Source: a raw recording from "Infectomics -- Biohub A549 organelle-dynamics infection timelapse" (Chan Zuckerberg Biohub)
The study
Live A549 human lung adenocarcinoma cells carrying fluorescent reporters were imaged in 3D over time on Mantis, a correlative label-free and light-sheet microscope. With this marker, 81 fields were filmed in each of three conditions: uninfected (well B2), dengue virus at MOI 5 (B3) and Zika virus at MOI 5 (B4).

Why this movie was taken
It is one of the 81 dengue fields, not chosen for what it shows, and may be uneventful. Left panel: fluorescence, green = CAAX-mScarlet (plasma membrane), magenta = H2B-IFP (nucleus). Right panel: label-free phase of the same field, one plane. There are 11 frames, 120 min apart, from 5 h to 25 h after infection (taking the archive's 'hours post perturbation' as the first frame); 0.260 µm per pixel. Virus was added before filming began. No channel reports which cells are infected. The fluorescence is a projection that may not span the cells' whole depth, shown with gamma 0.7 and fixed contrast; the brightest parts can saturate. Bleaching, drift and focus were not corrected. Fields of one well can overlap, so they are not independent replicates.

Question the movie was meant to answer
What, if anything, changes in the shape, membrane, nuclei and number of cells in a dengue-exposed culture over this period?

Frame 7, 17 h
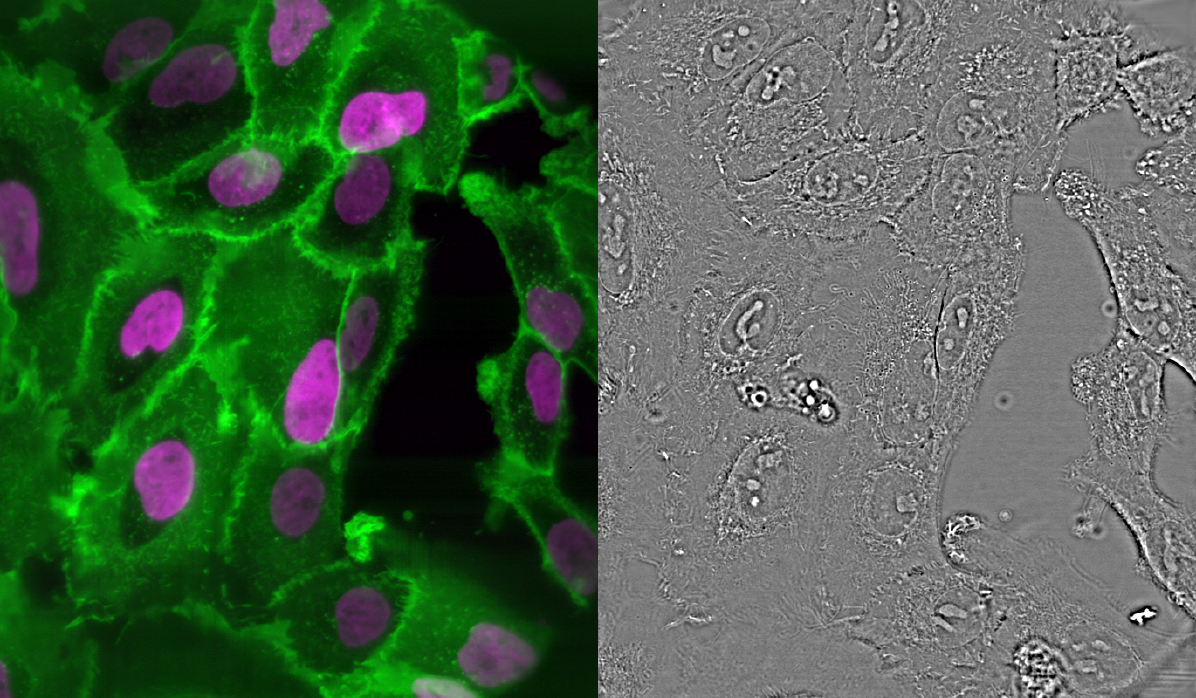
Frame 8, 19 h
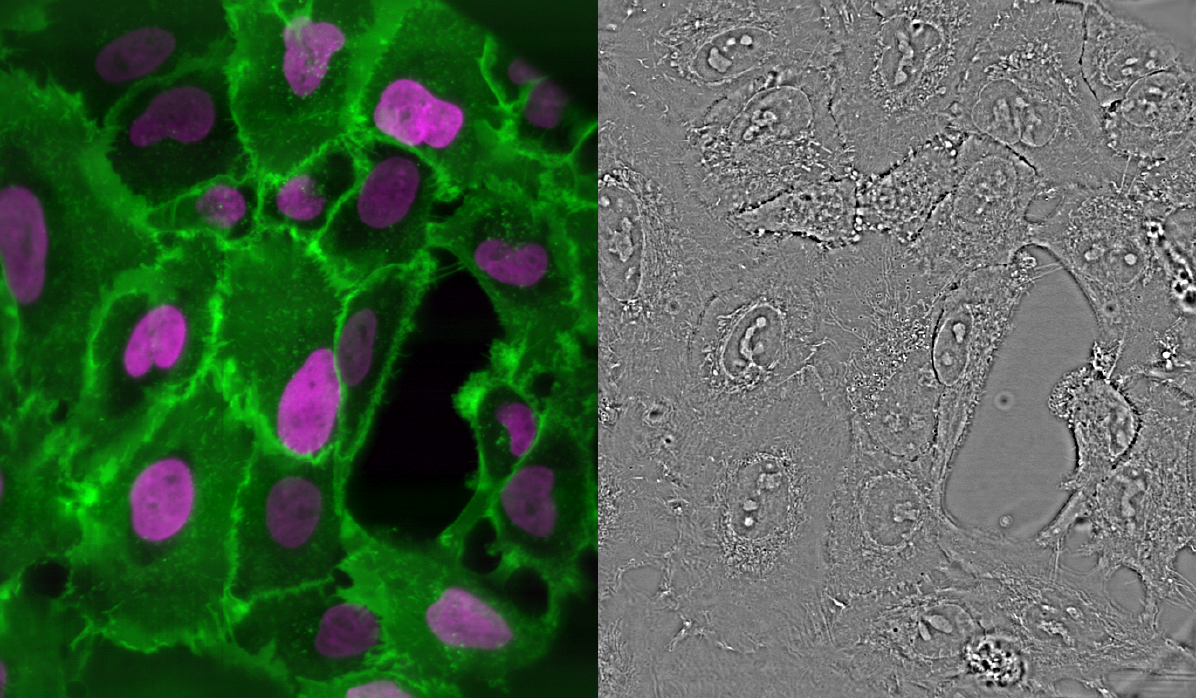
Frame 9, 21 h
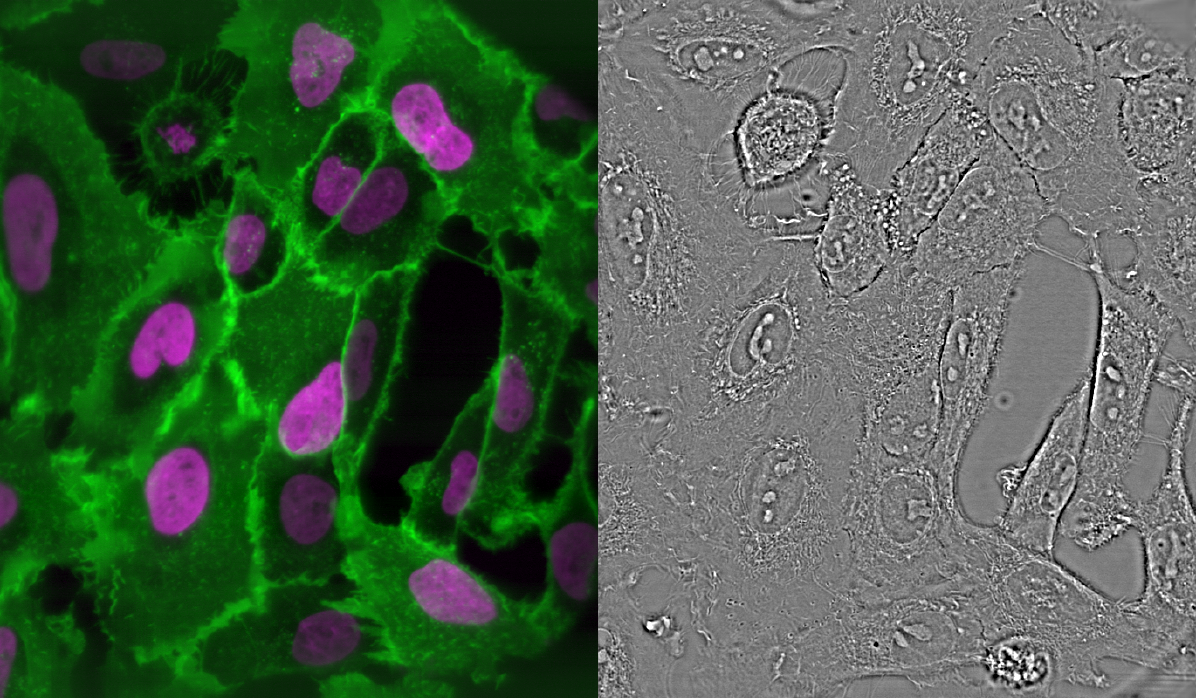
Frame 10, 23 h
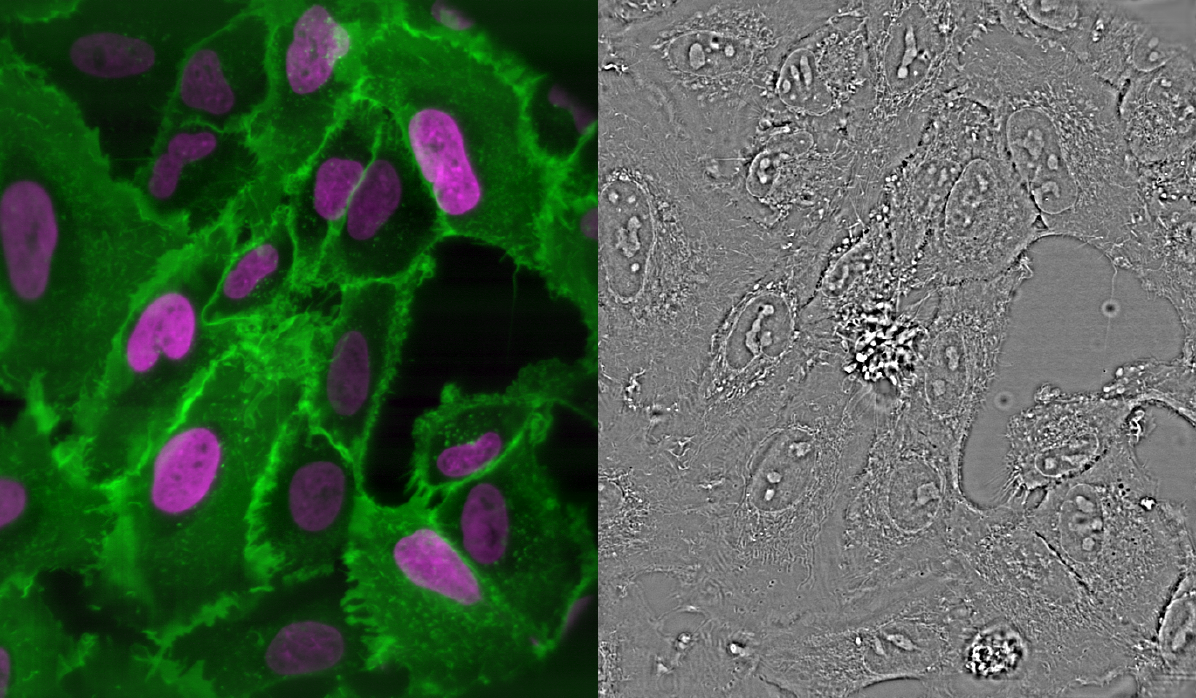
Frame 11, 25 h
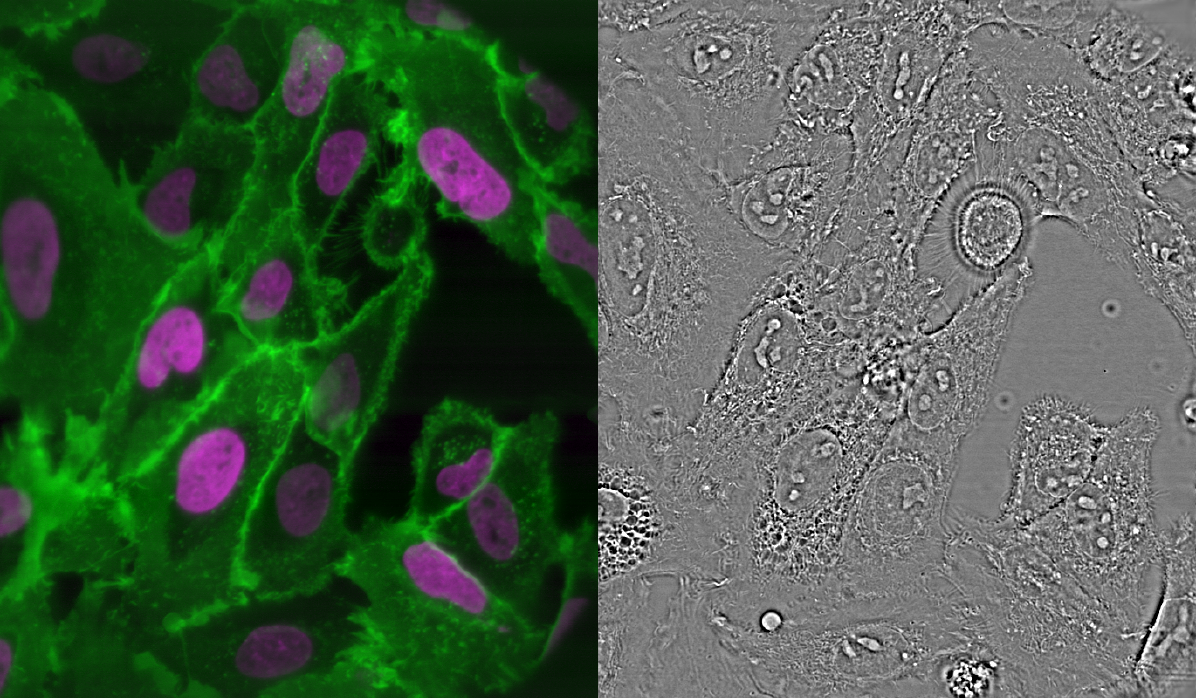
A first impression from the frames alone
Foamy cytoplasmic vacuoles appear within one two-hour interval in several cells. Frames: no cell is foamy at 23 h; at 25 h vacuoles crowd around nuclei in two cells and a milder patch lies in a third, with nuclei still interphase. Established: flaviviruses remodel ER and related Zika can cause ER-derived vacuoles. Inference: near-simultaneous onset in cells of different shape suggests a shared threshold, such as infection stage or osmotic, medium or light stress. A single well without an infection marker cannot separate these.

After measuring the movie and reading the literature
Bubbles suddenly fill a few dengue-exposed cells
About a day after dengue virus was added, 5 of about 60 lung cells in three filmed dengue fields had filled with fluid-looking bubbles around the nucleus, appearing between frames two hours apart, while none of 41 cells in two uninfected fields clearly did; whether the virus caused it is untested.

What could not be tested comes first: no channel marks infection, ER or endosomes, there is one well per condition, scoring was not blinded, and filming stops at 25 h. Cause, mechanism and fate are therefore inference.

What is seen. In the main dengue field, 3 of about 20 cells have ordinary cytoplasm at 23 h and dark, bright-walled holes around the nucleus at 25 h. Hole area in the perinuclear ring rises from 0 to 6.3% in the left-edge cell, 0 to 1.8% in the lower cell and 0.3 to 2.0% in the cleft-nucleus cell; two smooth neighbours end at 0.8 and 0.1%. Nuclei remain interphase.

It repeats in both other dengue fields opened: 1 of 24 cells at 23-25 h and 1 of 16 at 21-23 h, still foamy at 25 h. None of 41 cells in two uninfected fields is clearly foamy. In the Zika field 1 of 18 has sparse vacuoles. Five of about 60 against 0 of 41 is suggestive only (one-sided p about 0.07, cells not independent).

Against the reading: uninfected ring maxima at 25 h (1.8, 1.3%) match the two milder main cells; median values rise in all conditions; whole-frame counts do not discriminate; and a strict detector missed the main-movie foam. A small CAAX rim signal in two fields leaves an endosomal origin open.

Could imaging have made it? The phase image is one reconstructed plane, with no averaging over time. Reconstruction can produce bright-dark texture, but sharp, smooth neighbours in the same frame and persistence in one field argue against an artefact. Vacuoles moving into the plane could make onset look more sudden, and 2 h sampling cannot resolve it. The fluorescence projection could hide membrane rims. The display excerpt does not explain selective foam.

Biology. Dark lumens suggest watery, low-index compartments. Perinuclear position and published dengue-induced ER enlargement (PMC3366941) favour ER swelling; Zika paraptosis-like vacuolation (PMC6971992; PMC7508361) is a similar phenotype. The reader's shared threshold is only partly supported: 4 of 5 onsets share an interval, but most cells are spared and onset is seen only 2-hourly. Virus stage, B3-specific stress, spontaneous vacuolation and contact with dying cells all remain possible.

The record reports no result. I rate this a likely new case of known flavivirus-associated vacuolation; only its live timing in A549 may be new. Deciding test: blinded scoring of all 81 fields per condition and replicate wells, faster filming from 20 h, then ER, endosome and NS3 or double-stranded RNA staining of the same cells.

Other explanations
1. Osmotic, medium or light stress, about 15%. For: abrupt; 4 of 5 cells in the same interval. Against: about 17 of 20 cells in the main frame are spared, and 0 of 41 uninfected cells are clearly foamy. Stress confined to well B3 cannot be excluded.
2. Rare spontaneous vacuolation or a response to an adjacent dying cell, about 25%. For: debris touches the foamy cell in 005006 and lies beside the cleft/lower cells; p is only about 0.07. Against: cells touching debris in the Zika field stay smooth; the clear 000004 cell has no adjoining corpse.
3. As compartment, endosomal, lysosomal or macropinocytic, about 25%. For: fluid-like holes, and a small positive CAAX rim in 005006 (rim minus centre 4.34 +/- 0.73 grey levels) and 000004 (4.58 +/- 2.26), which goes against the ER reading. A549 can show methuosis with a drug (abstract only). Against: main-cell rims are within noise (1.8-2.3, SEM 1.5-3.4; 3-12 holes), and no foam pattern is visible in fluorescence.
4. As compartment, swollen mitochondria, about 15%. Foam replaces filamentous texture; no marker.
5. Imaging artefact, under 5% for the foam itself (see full report). A single phase plane could exaggerate how sudden onset is.
6. Lipid droplets, under 5%: expected high index (bright), whereas these are dark (established knowledge).

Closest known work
Nearest opened: PMC3366941 (passages read). DENV-2, MOI 5, 2fTGH cells: grossly enlarged ER visible by DIC at 12 h with viral proteins, absent in mock. Same virus and MOI; differs in cell line, fixed and stained cells, earlier time. Left as new: the live, label-free 2-hourly timing in A549, if it is the same process.
PMC6971992 (review, passages read): Zika ER-derived vacuoles and paraptosis-like death, citing Monel 2017 (not opened). Different virus.
PMC7508361 (passages read): Zika paraptosis-like vacuolation in human myoblasts. Different virus and cell.
PMC8121593 (passages read): dengue-exposed blood mononuclear phagocytes vacuolated, 82.5% versus 24.1% in mock at 24 h, linked to TNF-alpha. Different cell.
PMC9640912 (passage read): live ER expansion in DENV-infected cells; no vacuole text found.
PMC7290589 (passages read): Zika in A549; search words occur only in references.

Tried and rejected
Whole-frame dark-spot count: rises in all conditions and counts debris. Strict hole-cluster detector: catches two foam cells, misses the main-movie foam, hits debris. Nuclear brightness: lower and cleft cells rank 1 and 2 of 20 for H2B, and the 005006 cell 2 of 24, but the left-edge cell ranks 8 of 20 and bright uninfected nuclei are not foamy; a link is not shown and not formally excluded. Field overlap: all pair correlations at most 0.115 versus 1.0 for a shifted copy; overlap under 8% of the frame untested. Tracking failed for the left-edge cell before 21 h, and followed the adjoining nucleus in 000004, so those values are not used. A coarse-textured uninfected cell at the left edge of 000004, 23 h, was judged granular but not zoomed.

